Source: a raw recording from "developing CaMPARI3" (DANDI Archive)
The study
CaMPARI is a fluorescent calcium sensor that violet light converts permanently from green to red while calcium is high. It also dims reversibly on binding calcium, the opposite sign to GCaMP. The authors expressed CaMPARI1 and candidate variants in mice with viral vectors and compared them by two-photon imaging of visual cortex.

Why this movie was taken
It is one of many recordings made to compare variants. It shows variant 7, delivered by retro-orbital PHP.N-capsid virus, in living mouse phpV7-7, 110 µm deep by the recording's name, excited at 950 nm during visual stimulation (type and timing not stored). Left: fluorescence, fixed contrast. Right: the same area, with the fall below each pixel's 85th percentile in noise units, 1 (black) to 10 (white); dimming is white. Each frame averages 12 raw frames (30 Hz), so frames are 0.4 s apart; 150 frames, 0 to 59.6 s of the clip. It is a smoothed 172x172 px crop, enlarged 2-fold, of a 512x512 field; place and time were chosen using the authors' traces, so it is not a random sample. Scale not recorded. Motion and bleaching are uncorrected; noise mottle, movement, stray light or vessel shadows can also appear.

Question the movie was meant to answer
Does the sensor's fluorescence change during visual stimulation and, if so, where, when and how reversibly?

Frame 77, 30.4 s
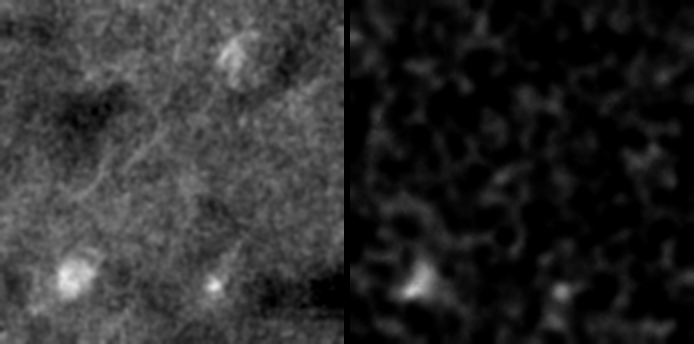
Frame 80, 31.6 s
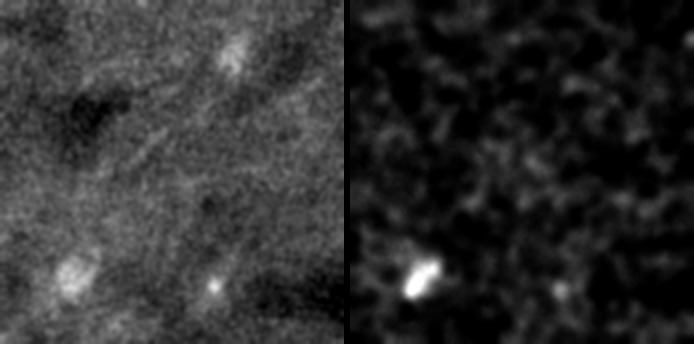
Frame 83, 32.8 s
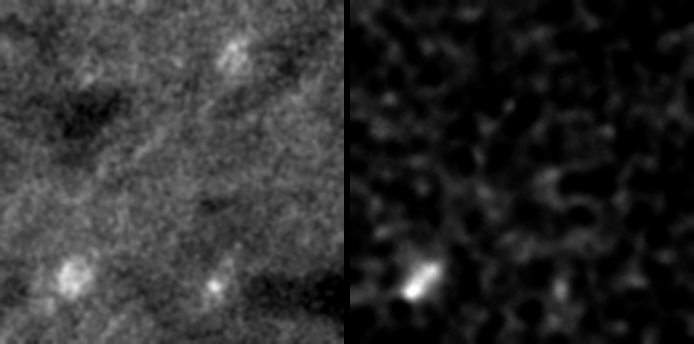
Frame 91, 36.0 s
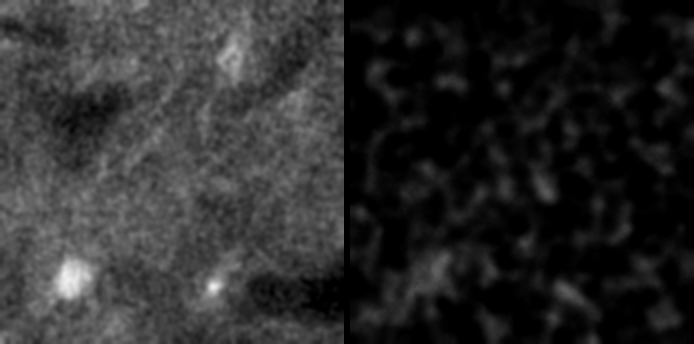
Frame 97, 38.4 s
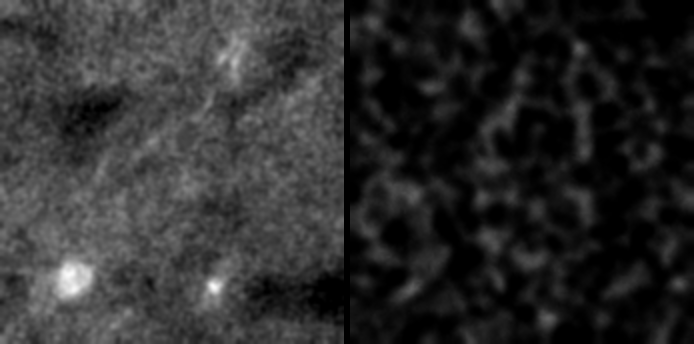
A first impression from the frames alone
Strong, slow, reversible dimming confined mainly to one bright body. Seen: the body dims from about 28.4 s, is about 34% down at 31.6 s (earlier notes), holds near that level to about 33 s, and is near baseline only at about 41 s, while the upper structure stays bright and the neuropil barely changes. Known: CaMPARI dims on binding calcium, and CaMPARI1 releases calcium slowly in vitro. Inference: probably calcium. A climb of some 3 s and a plateau of over 1 s are long for a few spikes, so a spike train, a slow sensor or a slow glial calcium event remain open. An axial focus change is not excluded.

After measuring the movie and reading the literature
One cortical cell dims slowly and recovers
In a living mouse's visual cortex, one cell-like body carrying a sensor that darkens when calcium rises lost about a quarter to a third of its signal above the local background over about three seconds and regained it over the next several, most likely ordinary activity seen through a slow sensor, although calcium itself was not tested.

What is not tested comes first. There is no z-stack, stimulus record or calcium-insensitive control, so calcium as the cause, and spikes as its source, are inferred. What is seen is one dip in one compact body, in a clip chosen because it contains a dip.

The body, probably a neuron's soma, darkens from about 28.8 s, is lowest at 31.6-32 s, stays near there for a little over a second, is half recovered by 34.4 s and 90% recovered by 38 s. The raw fall is 10-12%. Above the local background it is 26-34%, depending on the baseline; the quoted 34% is reproduced with the clip's 85th percentile. Of 220 random discs none dipped more than 10.4 units at any time; the body dipped 35.8. Averaging and smoothing over 0.4 s cannot make a dip this long, and it is in the plain fluorescence panel.

Could tissue movement do it? The body dims in proportion to its starting brightness, keeping its pattern (r = 0.98) and width. A blur costing the body 22% would cut contrast elsewhere to 0.61; it stayed at 0.945, within its usual range, and the upper structure's contrast was not reduced. Against a purely private cell signal, the small bright spot dims 16% in the same seconds, and body and field contrast are weakly linked. Local axial motion is not excluded. The later dip at 49-52 s is weaker evidence, because field contrast is lowest around then.

The time course needs no unusual process. CaMPARI1 releases calcium in vitro with a time constant of 3.4 s; recovery here fits 1.4-3.2 s with a fixed baseline, though 10.9 s with a free one. A few seconds of spiking and slow unbinding would suffice. A glial event is less likely, but the promoter is not stored. Stimulus locking cannot be told: no 8 s rhythm was reliable, and the two dips begin at different phases.

Dips beyond every random disc occur in at least one cell-like body in 4 of 5 other movies, and in 10 of 13 bright structures tested including this movie's. The fifth lost its image. In one, three bodies dip together, which shared drive or shared movement could explain.

PMC9871923 already reports V1 neurons dimming with CaMPARI1 at 950 nm, with example traces according to its caption. The record reports no result for this cell, and I found no CaMPARI3 paper. What remains new is one rough example in variant 7: an ordinary sensor response.

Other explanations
1. Axial focus shift, alone or added (about 13%). For: the spot falls too; the lowest run of x-shift (-0.3 movie px, 0.15 raw px) is at 30.8-33.6 s, though it was only -0.1 with a wider mask; body width is a weak test, since a blur giving this loss adds only about 1-3 px. Against: field contrast and upper structure not reduced as blur would. Lateral blur only imitates leaving a 3-D soma, and local tissue motion would escape this test. The 49-52 s dip is more doubtful: field contrast has its minimum there (0.888 near frame 122) and the upper structure also dips (0.885; deepest at 48.4 s).
2. Field-wide light loss, bleaching or vessel shadow (about 2%). Neuropil -1.2%, vessel -0.3%, upper structure 0%, with recovery.
3. Slow glial calcium event (about 4%). Time course allows it. Against: compact body, FWHM about 11 um if the field is 300 um as in PMC9871923 (inference); neuron-favouring PHP.N capsid (established knowledge, not tested). Promoter not stored.
4. Noise (below 1%).
5. Stimulus-driven or spontaneous: cannot tell. 321 s fits 40 trials of 4 s grating + 4 s gray (inference), but no 8 s rhythm was reliable in 0 of 5 movies' body traces, and the two dips start at about 6.7 and 2.3 s of such a cycle. In rec_15979949 three bodies dip together at about 38 s, which shared drive or shared movement could both give.

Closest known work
PMC9871923 (opened, passages read): the nearest. Mouse V1, CaMPARI1 and CaMPARI2, green channel at 950 nm, 30 frames/s, 512x512, gratings of 4 s with 4 or 8 s gray. Reports fluorescence decreases in some neurons during stimuli; its Figure 4A caption says it shows example traces from tuned cells, so probably dips of this kind (figure not seen). Differs: original CaMPARI1/2, not variant 7; local injection, not retro-orbital PHP.N; no single-event rise or recovery times in the passages read. Left as new: only one example in variant 7, with a rough recovery time.
PMC6202339 (opened, passages read): CaMPARI1 k_off 0.29 per s (tau 3.4 s), CaMPARI2 1.43 per s; V1 calcium responses to gratings. Differs: protein kinetics in vitro, no variant 7.
PMC10570384 (opened, passages searched): PHP.N-packaged flex-CaMPARI2 in cortex, but photoconversion snapshots and local injection.
Fosque et al. 2015 (Science; not opened, cited inside PMC9871923): the original CaMPARI, cited there for the same dimming.

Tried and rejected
- Noise: two random-disc controls, rejected.
- Lateral motion: 0.3 px or less with the body masked; the body trace was the same with and without registration.
- Field-wide defocus: tested with a simulated-blur positive control, not seen at this event; local axial motion not tested. Width alone is a weak test.
- An arc at the body's upper right in frames 75-80, suspected as a focus change: 30.0 and 26.1 against 25.0, SD 4.7, so not used.
- Bleaching: the subtracted trace returns to about 1.1 at 45 and 56 s.
- My own earlier statement that 34% was overstated: withdrawn; -33.6% with an 85th-percentile, annulus-subtracted baseline.
- Projection, averaging and excerpting: averaging 12 frames and 0.4 s smoothing can round edges but cannot make a 3 s fall with a tail of several seconds; the 85th-percentile reference affects only the right panel, and the dip is in the left. Excerpting selected the event, so its presence and depth are not typical.
- 8 s rhythm: not found, with no known-stimulus movie as a positive control, so this null says little.
- Mid-field dimming at 49-51 s: 8 units against SD 4; not pursued.

